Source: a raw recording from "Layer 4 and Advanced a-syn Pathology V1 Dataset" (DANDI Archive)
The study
Alpha-synuclein preformed fibrils, which seed Lewy-like aggregates, were injected into mouse primary visual cortex (V1), and neuronal calcium was imaged there in vivo months later. Scnn1a-Cre:GCaMP8s mice were used for layer 4 and Thy1-jRGECO1a mice for advanced pathology.

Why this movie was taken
It is one of many runs collected to follow V1 activity after injection. Live mouse 1420, 4 months after injection; the file does not say whether it received fibrils or was a control. The run is labelled DG, read as drifting gratings; stimulus times are not stored. Two-photon imaging of GCaMP8s, mainly in layer 4 excitatory neurons, brighter when they fire; it does not label aggregates. Left: fluorescence. Right: dF/F in the same field against each pixel's 30th percentile in this clip, 0% black to +61% white; fine speckle is noise, embossed edges are tissue motion. Excerpt of raw frames 687-1286 of 1500 (10 Hz), 4 averaged per frame, so 0.4 s per frame, 0-59.6 s clip time. Rigidly aligned (largest shift 5 px), smoothed, fixed contrast. Spatial scale not recorded; view may be rotated or mirrored. Not chosen for content; may be uneventful.

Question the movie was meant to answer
Which cells, if any, change in GCaMP8s fluorescence during the run, when, where, and how synchronously?

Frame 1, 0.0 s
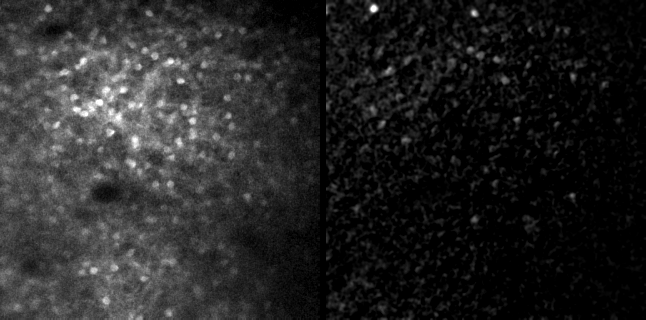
This is a patch of living primary visual cortex in which mainly layer 4 excitatory neurons carry GCaMP8s. These cells receive visual input from the thalamus and pass it to other cortical layers. When one fires, calcium enters through voltage-gated channels, binds the sensor and raises its fluorescence, which then decays as calcium is cleared, so the signal follows spiking indirectly. The small bright spots are cell bodies, and the haze between them is probably neuropil plus out-of-focus cells. The dark, sensor-free gaps are probably blood vessels. In mouse V1 generally, neighbouring neurons often prefer different grating orientations, so a grating tends to recruit scattered cells rather than one block. The run asks whether such responses persist four months after injection, but aggregates are unlabelled and this mouse's treatment is unknown.

At this moment the population is mostly near its baseline, with sparse activity. Two cell bodies near one edge of the field stand well above their own baselines in dF/F, and a scattering of others is weakly raised. Many somata that are bright in raw fluorescence show little dF/F, so their brightness probably reflects sensor level, resting calcium or focus more than current firing. One frame cannot tell whether the active cells are driven by a stimulus or firing spontaneously.

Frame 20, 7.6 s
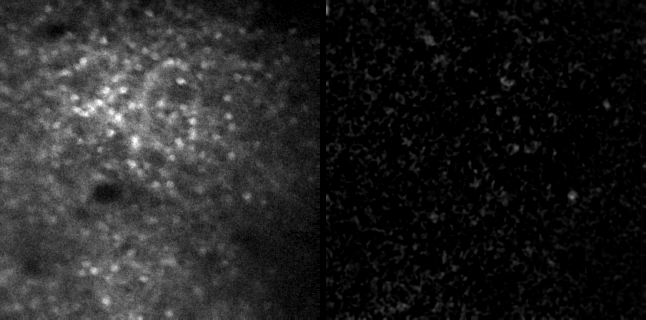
Over these seconds different neurons take turns firing, while the diffuse signal makes one brief rise across most of the field. Of the two cells active at the start, one stays clearly raised until about 2.4 s, then fades slowly and is still weakly up at 6.8 s. The other sags by 1.6 s, climbs from 2.4 s to a peak at 3.6 s and stays strong to 5.6 s, so it probably fired repeatedly before its calcium had cleared. A neighbour joins it at 2.8 s and fades over about two seconds. Other cells have brief transients: a pair elsewhere, one up at 0.8 s and its partner at 1.2 s, and a mid-field soma at 5.2 s. Such staggered, scattered activity would fit either neurons with different grating preferences or spontaneous firing, and without stimulus times these cannot be separated.

At 2.8 s the field brightens by about a tenth, and at 5.6 s it drops about a tenth below baseline. Shared neuropil activity could do this. However, the dark, probably vascular gap changes by nearly the same fraction as the tissue, so out-of-focus light or a field-wide brightness change is equally possible. By 7.6 s almost every cell is near baseline, with one soma weakly raised, but many somata also blur and dim while a ring around a dark gap sharpens, so this quiet is partly a focus shift.

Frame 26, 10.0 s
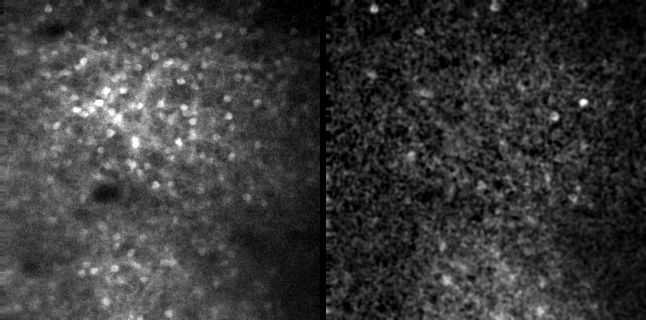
One neuron near the edge of the field now dominates. It brightens by nearly half relative to its surroundings at 8.0 s and is still about 40% up at 8.4 and 8.8 s, and again from 9.6 to 10.0 s, so it probably kept firing. Its apparent dip in dF/F at 8.4 to 8.8 s mostly follows a dimming of the whole field, and tissue movement interrupts its trace at 9.2 s. A close neighbour is raised at 9.6 and 10.0 s. A mid-field soma raised at 8.0 and 8.4 s has faded by 8.8 s, and another cell stands out mainly at 9.6 s, so firing remains scattered.

At 9.2 s all somata smear in the same direction, showing that the brain moved. By 9.6 to 10.0 s cell bodies are sharp again and fluorescence is raised broadly, most in one part of the field, where several somata also brighten. That unevenness suggests a shared neuropil rise, perhaps from visual drive or movement-related arousal, which boosts V1 activity in other mouse studies. However, the tissue's return to focus probably contributes, so this is not yet clear population synchrony.

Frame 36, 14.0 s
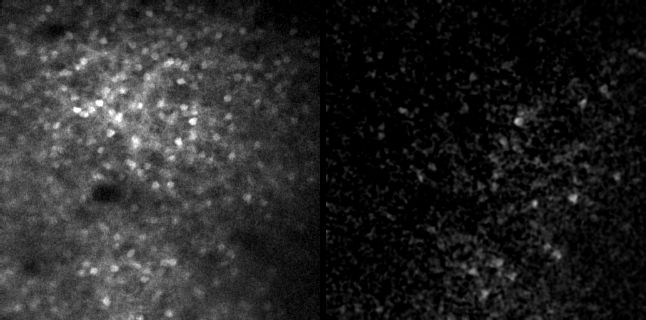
The shared rise peaks and then subsides in steps, while different neurons fire in turn. The diffuse signal is highest at 10.4 s, dips by 11.6 s, recovers at 12.0 s, and is low across most of the field from 12.8 s. Many somata are still sharp at 12.8 s, so defocus does not explain the fall. Waning synaptic drive to the neuropil with calcium clearance could, but so could a small field-wide brightness change.

The previously dominant edge neuron fades by 10.8 s, is partly up again at 11.6 and 12.0 s, then weakens, which suggests repeated bursts. Another cell appears at 12.0 s, peaks at 12.4 s and is still raised at 14.0 s, longer than a single brief GCaMP8s transient would normally last, so it probably kept firing. Two neighbours in the densely labelled part light up together at 12.4 s and fade through 13.2 s, the most nearly joint onset so far. By 14.0 s a mid-field soma and a loose cluster elsewhere are up, even as the background is low. This resembles recruitment of a small subset, perhaps by a new grating, though spontaneous firing remains possible.

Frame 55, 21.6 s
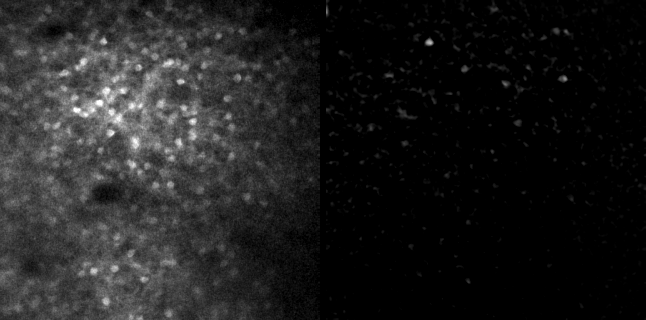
Layer 4 shifts between small sets of active neurons, with the clearest co-activation so far at 19.2 s. Two widely separated somata are then strongly raised together, but with different histories: one has been moderately raised since 15.6 s, while the other jumps only at 18.8 to 19.2 s. Several others, including the mid-field cell active at 14.0 s, rise less. Before them, another soma stands out alone at 18.0 and 18.4 s and is gone by 20.0 s. Both cells of the pair are much weaker by 20.4 s, as expected if firing slowed and calcium was being cleared. The first climbs again at 21.2 and 21.6 s alongside a few other cells, suggesting renewed firing, while the other stays quiet. The loose cluster seen at 14.0 s is gone by 16.4 s, so its activity was brief.

The diffuse signal also waxes and wanes, raised at 15.2 s, almost absent at 16.8 s, highest from 18.0 to 18.8 s and low at 21.6 s. Somata remain sharp at 16.8 s, so this is not defocus. Fluctuating neuropil drive is plausible, but the vascular gap dims by about the same fraction, so a field-wide brightness change could look the same. Whether gratings drive any of it is unknown.

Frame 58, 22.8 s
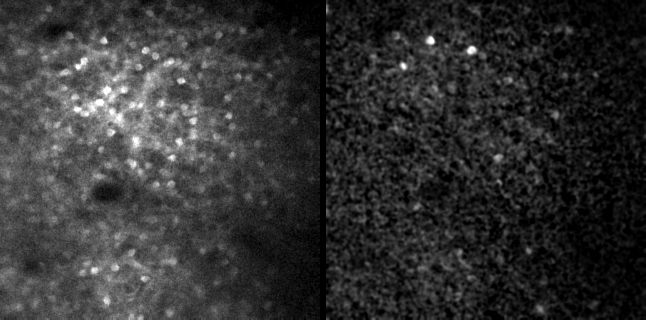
Three neurons in the same part of layer 4 overlap in activity, but start one after another rather than together. The cell already raised at 21.6 s weakens slightly at 22.0 s, then climbs through 22.8 s, so it probably fired again before its calcium had cleared. A second soma rises by 22.0 s, peaks around 22.4 s and is falling at 22.8 s, while a third jumps up only at 22.8 s. Beside the third, a weakly raised cell has faded by then. Staggered onsets within about a second would fit cells sharing some drive, perhaps a grating, but spiking at different times; chance overlap of spontaneous firing is also possible.

The diffuse signal recovers too, first on the side holding the second cell at 22.0 s, then across nearly the whole field. This probably reflects renewed neuropil activity, though some somata also sharpen, so a depth shift may contribute.

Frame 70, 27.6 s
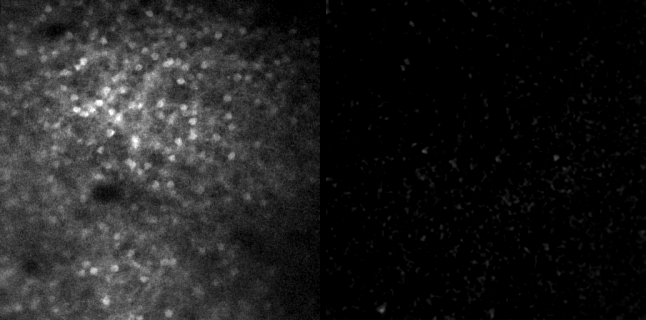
The layer 4 population moves from staggered firing into its longest quiet spell so far, with almost no soma raised from 25.6 to 27.6 s. Of the three overlapping neurons, all weaken by 23.6 s while cell bodies are still sharp, and two are near baseline at 24.4 s, so their firing had probably stopped and calcium been cleared. The third, the weakest at 22.8 s, brightens again from 24.0 to 24.8 s, suggesting a separate burst, and has halved by 25.2 s. A mid-field soma stands out only at 25.2 s, as a short burst would.

The diffuse signal is already uneven at 24.4 s, collapses by 24.8 s and is almost absent again at 27.6 s, when only an edge soma is weakly up. Cell bodies are fairly sharp then, so this lull is not the defocus seen at 7.6 s. The silence of individual somata points to reduced firing. The field as a whole is no darker than in the dips at 5.6 and 16.8 s, and part of its dimming could be blood volume or field-wide brightness. A gap between gratings or a drop in arousal is possible, but neither was recorded.

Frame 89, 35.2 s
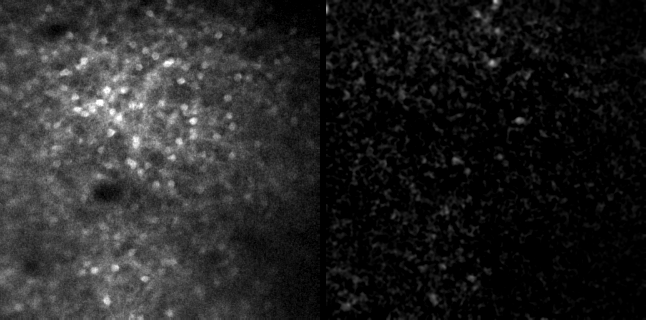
The layer 4 neurons come out of the lull one after another, then form the clearest small co-active group yet. The diffuse signal rises at 28.8 s, mainly in the densely labelled part. One mid-field soma leads, rising at 29.2 s and strongest at 29.6 s. A soma near the edge takes over at 30.0 s and peaks at 30.8 s. A third, near the first cell, is weakly up at 30.0 s and jumps at 30.8 s. At 31.2 s all three are bright, the first having sagged and risen again, so the group is an overlap of staggered bursts and not a joint onset. The diffuse signal, which surged at 30.8 s, has already dropped by then, so these cells are not simply following it or a change in focus. Shared grating preference could link them, but so could chance.

By 32.8 s the three are faint, their calcium largely cleared, and a different soma that peaked at 32.4 s stands out. The diffuse signal surges again at 34.0 and 34.4 s, though streaking at 34.0 s shows movement contributes. One soma rises only for an instant; another rises with it and stays up to 35.2 s, so it probably kept firing. The leading cell of the earlier group is modestly raised again at 34.8 and 35.2 s, suggesting weak renewed firing.

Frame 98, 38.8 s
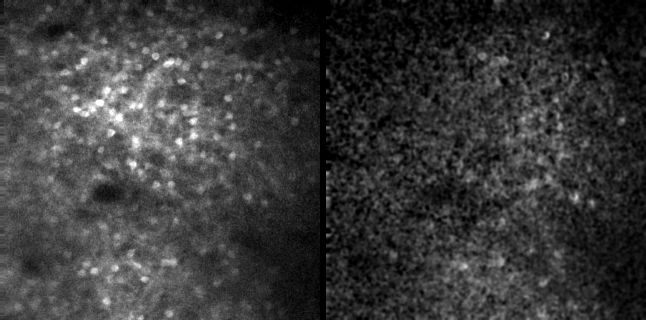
The layer 4 population falls quiet, then its diffuse signal rebounds across nearly the whole field. The soma raised since 34.0 s holds through 36.0 s, fades through 36.4 and 36.8 s, and is near baseline by 37.2 s. Activity lasting almost three seconds fits repeated spiking better than one short burst. Two other somata are up only around 36.4 s. A previously silent mid-field soma then gives the strongest transient of these seconds at 37.2 s and has halved by 37.6 s, so firing stays sparse and staggered. By 37.6 s the field is nearly as quiet as in the lull at 27.6 s.

The diffuse signal is up by 38.0 s and fairly even at 38.4 s, with few cells standing out. Shared synaptic drive to the neuropil could do this without much somatic firing, although a blood-volume, focus or field-wide brightness change would look similar. At 38.8 s it becomes uneven and several somata brighten, but the tissue has shifted and some cell bodies newly sharpen into rings, their sensor-poor nuclei now resolved. Much of this apparent co-activation may therefore be a change of depth, not synchronous firing.

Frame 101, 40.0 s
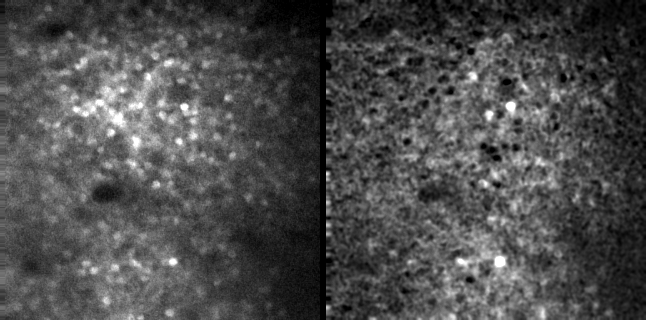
A small group of neurons lights up almost together as the tissue moves and the whole field brightens. Before this the diffuse signal thins in the densely labelled part at 39.2 and 39.6 s but stays raised elsewhere, so the population as a whole does not fall quiet. Most cell bodies stay sharp, so defocus is not the reason; a local drop in neuropil activity is possible. One soma raised at 38.8 s persists at 39.2 s and fades by 39.6 s, so at least part of that earlier activation was probably real.

By 40.0 s two neighbouring somata and a third far from them are strongly raised, a few others less so, and fluorescence jumps by about a tenth across nearly the whole field, vascular gap included. Onsets within 0.4 s would fit shared visual or arousal-related drive. However, many other somata dim and blur, appearing as dark spots below baseline, which points to a depth shift more than suppressed firing. The brightest cells probably fired, since they also stand out in raw fluorescence, but some could have moved into focus, and the diffuse jump is likewise ambiguous.

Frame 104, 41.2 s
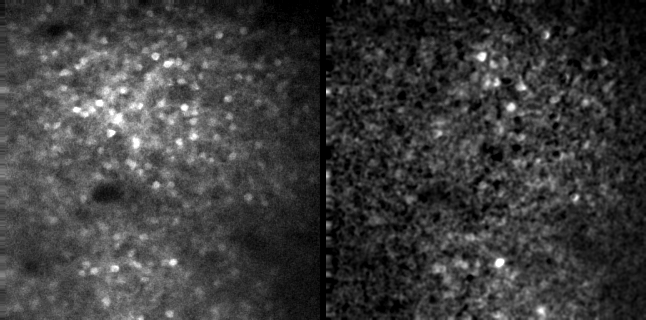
The co-active group breaks up as some of its layer 4 neurons fall silent and others take over. One of the neighbouring pair and the distant soma active at 40.0 s stay strongly raised relative to their surroundings through 41.2 s. Because many cell bodies sharpen over the same interval, a passing depth shift explains these two poorly, and sustained firing is more likely. The other pair member is still up at 40.4 s, weakens by 40.8 s and is lost by 41.2 s, which fits either a short burst or its leaving focus.

New cells join in sequence: one toward the edge stands out at 40.4 and 40.8 s, while another peaks at 40.8 s as a ring around its sensor-poor nucleus and is weak by 41.2 s. A third, also new at 40.8 s, remains up at 41.2 s. The diffuse signal is at its highest yet at 40.4 s, then falls while somata are sharp. Shared neuropil drive may have subsided before the most persistent neurons did, but the vascular gap dims in step, so a field-wide change cannot be excluded. A grating or arousal could have supplied any such drive; neither was recorded.

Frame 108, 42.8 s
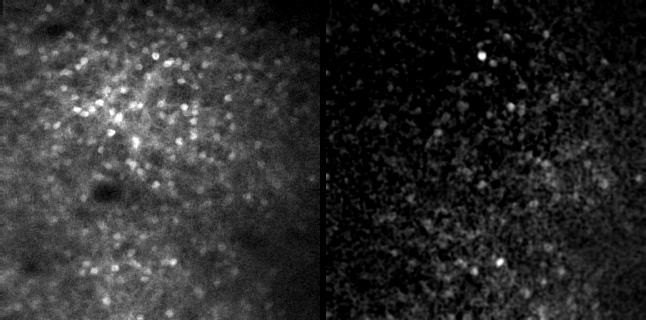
A few neurons keep firing as the signal around them dies away, and at 42.4 s more somata stand out from their surroundings than at any time so far. Three cells already bright at 41.2 s persist. The lower, distant soma weakens only slightly by 42.8 s, and the surviving member of the earlier pair holds too. The third is steady until 42.0 s, then nearly doubles its rise above its surroundings at 42.4 s and stays there at 42.8 s, which suggests a fresh burst on top of calcium not yet cleared.

The cell that appeared as a ring at 40.8 s is bright again at 42.0 s, when two more cells also stand out; the group has weakened by 42.8 s, fitting a brief overlap of firing followed by calcium clearance. A common grating could link them, but so could chance, and tissue movement at 41.6 s and a changed depth may have brought some into view.

The diffuse signal drops sharply after 42.0 s and is nearly gone among the most densely labelled cells by 42.8 s, yet lingers elsewhere. Somata there stay sharp, so defocus is unlikely. Waning neuropil drive is possible, as is a brightness or blood-volume change. Sustained firing in a few cells therefore outlasts the local diffuse signal.

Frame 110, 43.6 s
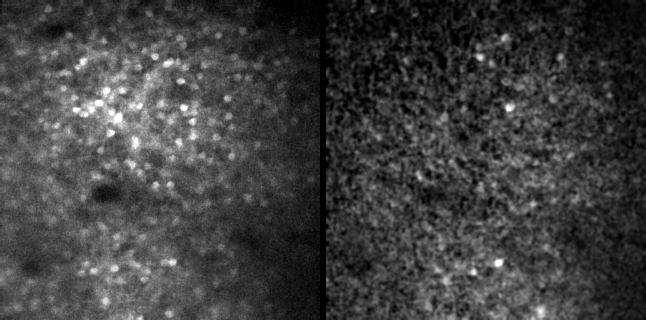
The layer 4 population recovers from its local lull as the diffuse signal returns, while the persistent neurons diverge. At 43.2 s the most densely labelled part of the field is still near baseline. By 43.6 s it has brightened, making the diffuse signal broad again. This would fit returning synaptic drive, but the vascular gap brightens at least as much as the tissue, and several somata also sharpen or newly stand out in raw fluorescence, so a small depth shift or field-wide brightness change probably contributes.

One persistent soma weakens clearly by 43.6 s, as expected if its firing slowed and calcium was being cleared. The lower one sags a little at 43.2 s and then holds that level relative to its surroundings, so its brighter dF/F at 43.6 s mostly reflects the diffuse rise; its neighbour stands out most at 43.2 s and then weakens. The surviving pair member, dimmer at 43.2 s, looks strong again at 43.6 s, partly for the same reason, and a few others rise more weakly. The broad rise thus comes with little clear new firing, whether or not a grating supplies any drive.

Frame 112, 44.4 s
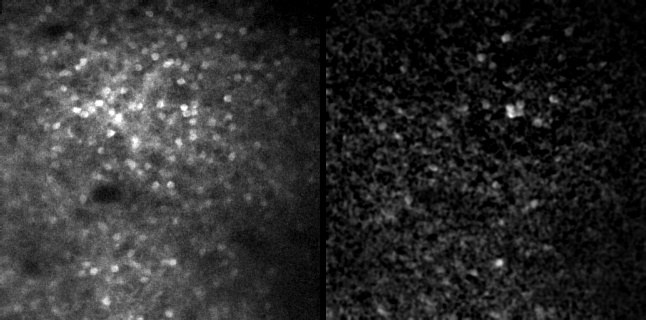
The layer 4 population loses its shared signal again, while firing becomes concentrated in a tight local group. The diffuse rise of 43.6 s roughly halves across the whole field at 44.0 s and falls further by 44.4 s, lingering most away from the densely labelled part. Cell bodies stay fairly sharp, so defocus is unlikely; falling neuropil drive or a field-wide brightness change could both produce the drop.

One soma strongly raised at 43.6 s stays high, and by 44.4 s cells immediately beside it are up too, only faintly evident at 44.0 s. They also stand out in raw fluorescence, so a near-joint burst is plausible, perhaps from shared input, although a slight shift in position or depth could have exposed some of them. Elsewhere, a weakly raised soma peaks at 44.0 s and is much fainter by 44.4 s, as a brief burst would be. The persistent lower soma dims in dF/F only as its surroundings dim, so it probably kept firing or cleared calcium slowly, while its weaker neighbour loses part of its signal.

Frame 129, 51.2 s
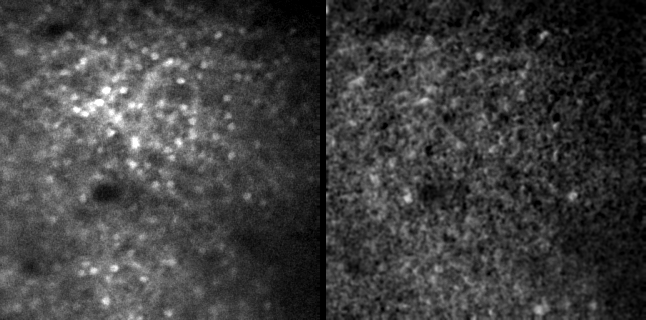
The layer 4 population alternates between near-silence and broad diffuse brightening, while only a few neurons fire. The tight group is faint by 45.6 s, when diffuse signal is nearly absent across the densely labelled part of the field, yet the persistent lower soma stays raised until about 47 s, fading slowly. Cell bodies are sharp then, so reduced firing is likely for the cells that went dark.

Diffuse signal returns from 46.0 s and stays high through 47.6 s, then falls by 48.0 s, when one mid-field and one edge soma stand out; the edge cell had been bright since 47.6 s. At 49.6 s three separated somata jump together just before movement smears the tissue at 50.0 s, so an arousing event may have preceded the movement, although a depth shift at its start could mimic this. Most paired bright and dark edges at 50.0 s are not firing, and by 50.8 s two of the three are at baseline.

By 51.2 s the diffuse signal is broad while few somata are raised; one of the three is up again and a different cell newly so. Arousal accompanying the movement could drive this, but several somata remain soft, so depth or brightness changes may contribute.

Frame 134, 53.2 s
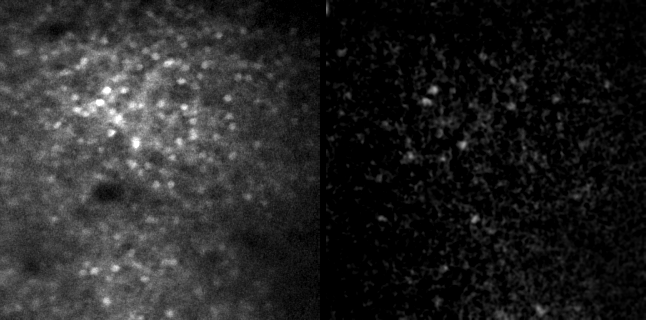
The layer 4 population's shared signal peaks and then collapses, and a new scattered set of neurons fires as it wanes. Diffuse fluorescence is highest from 51.6 to 52.0 s, falls by 52.8 s and is almost absent at 53.2 s. Waning neuropil drive and calcium clearance could explain the drop, but the vascular gap dims by about as much as the tissue, so out-of-focus light, blood volume or field-wide brightness could equally do so.

The two somata that stood out at 51.2 s fade, one by 51.6 s and the other by about 52.4 s. In the densely labelled area, two neighbours are active but out of step: one is prominent at 51.6 and 52.4 s, the other at 52.0 s. Several distant cells stand out by 52.4 s, while a mid-field soma peaks only at 52.8 s. These cells remain weakly raised at 53.2 s, outlasting the diffuse signal. A grating or lingering arousal could have recruited them, but their staggered peaks argue against one synchronous burst.

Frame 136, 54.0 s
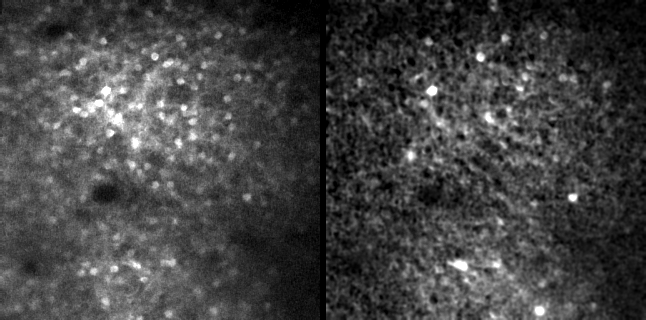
The layer 4 population swings from near-silence to one of the widest co-activations of the clip. By 53.6 s the diffuse signal is returning unevenly, and several widely separated somata are already rising, including an isolated cell and one near the edge. By 54.0 s these are strongly raised, the diffuse signal covers nearly the whole field, and others have joined, one of which was not evident at 53.6 s. Onsets within about 0.8 s, spread across the field, would fit a shared input such as a grating or arousal.

One densely labelled soma, weakly up at 53.2 s, climbs to a strong signal while its neighbour stays weak, so recruitment is still selective. A lower cell appears elongated, either a soma with a proximal process or two touching neurons.

Cell bodies also sharpen into rings and dark spots appear in dF/F, so a depth shift probably inflates the apparent synchrony. Still, the progressive rise of several cells makes firing likely.

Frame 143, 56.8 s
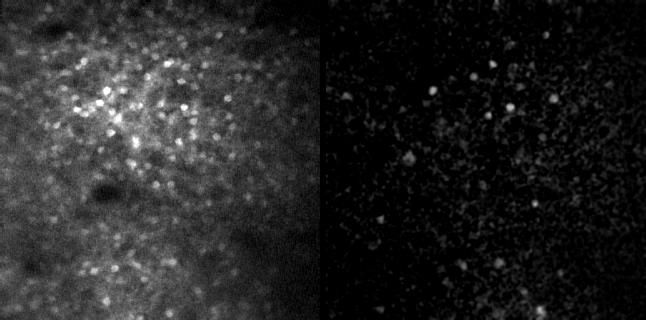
The layer 4 co-activation breaks up cell by cell, showing that recruited neurons differ in how long they fire. The isolated soma is fading by 54.8 s, while the lower cell stays bright until about 55.6 s. One densely labelled neuron and one edge neuron, which roughly doubles its fluorescence at 54.8 s, remain raised to 56.8 s, probably through repeated spiking. The lower cell looks compact by 54.4 s, so its earlier elongation was probably movement smear or a weak neighbour, not necessarily a process. A thin branched signal at 54.4 s could be a dendrite, but it is too brief to identify. A soma at the far side rises at 55.2 s and peaks at 55.6 s, and at 56.0 s two more separated somata stand out, consistent with staggered recruitment.

Diffuse signal is strongest at 55.2 and 55.6 s, especially in the less densely labelled part, then declines before collapsing almost everywhere between 56.4 and 56.8 s. Somata stay sharp, which argues against defocus. The active cells dim in dF/F at the same moment, yet several hold or gain relative to their surroundings, and the vascular gap darkens with the tissue. That favours a brightness change shared by the whole field, with falling neuropil activity as a possible contributor, over all these neurons stopping together.

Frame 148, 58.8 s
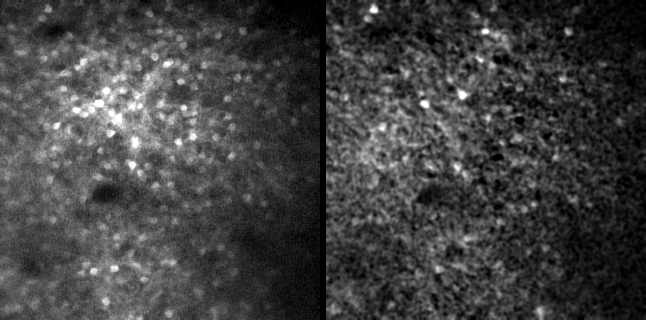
The layer 4 population settles into one of its deepest lulls, then begins a new broad activation with a different leading set of neurons. Apart from a faint diffuse flicker at 57.2 s, fluorescence falls until 58.0 s. The somata left over from the last co-activation dim gradually over more than a second. Tapering spiking and calcium clearance fit this, though some of these weak spots may simply be cells held in better focus, since somata stay sharp.

Diffuse signal returns at 58.4 s, more in the less densely labelled part, and covers nearly the whole field by 58.8 s. One densely labelled soma strengthens at 58.4 s and is bright by 58.8 s. A nearby soma and one by the far edge, both weak at 58.4 s, also become strong. This stepwise build-up in individual cells makes real firing likely, perhaps under shared visual or arousal-related drive. The diffuse part is less certain: the dark, probably vascular gap brightens by nearly the same fraction as the tissue, which light spilling in from active neuropil or a field-wide brightness change would both produce. Dark spots where other somata dim suggest that a depth shift contributes too.

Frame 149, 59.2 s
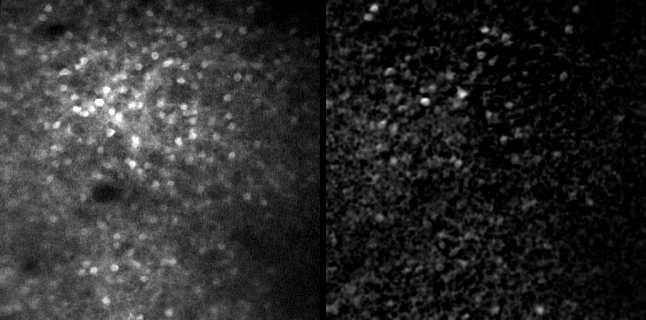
The broad activation in layer 4 proves short-lived: the diffuse signal collapses across nearly the whole field within 0.4 s, while a few neurons hold their calcium. The two bright, densely labelled somata remain the strongest there, though both weaken, and a close pair near the edge stays raised. Persistence through the collapse supports real firing in these cells, with their calcium now probably starting to clear or their spiking slowing. The soma near the far edge has dropped further.

Several other cell bodies now stand out weakly against the darker background, one as a crescent and others as rounded outlines. Small movement or a depth shift explains these at least as well as new spiking. Falling neuropil activity could contribute to the drop, but its abruptness, its near-uniformity and the matching dimming of the vascular gap also fit a field-wide brightness or focus change, so the brief diffuse surge is weak evidence for shared synaptic drive.

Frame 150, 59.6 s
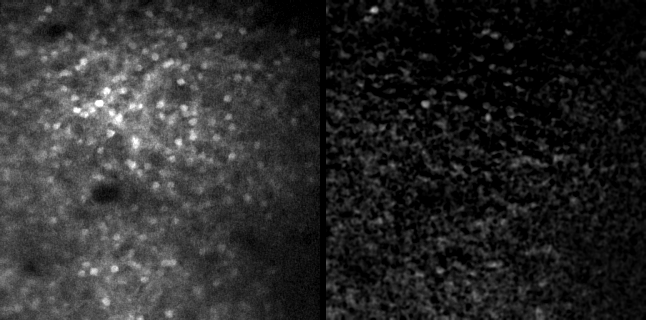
The layer 4 neurons that outlasted the collapse now fall quiet too, so the clip ends with only a few cells raised. Of the two bright, densely labelled somata, one keeps a moderate signal while the other drops to faint. In the close pair near the edge, one cell remains strong and its partner nearly vanishes. This unequal decline fits calcium clearance after firing that slowed or stopped at different times. Another soma stays weakly raised. However, cell bodies soften in raw fluorescence and the upper field streaks sideways, so movement probably exaggerates the losses.

The crescent and most of the rounded outlines seen at 59.2 s are gone within 0.4 s, which fits passing displacement better than spiking, though brief, weak firing is not excluded. The diffuse signal shows no new surge. Across the clip, sparse, staggered firing is better supported than population-wide synchrony, and neither a grating response nor an effect of fibrils can be judged from it.

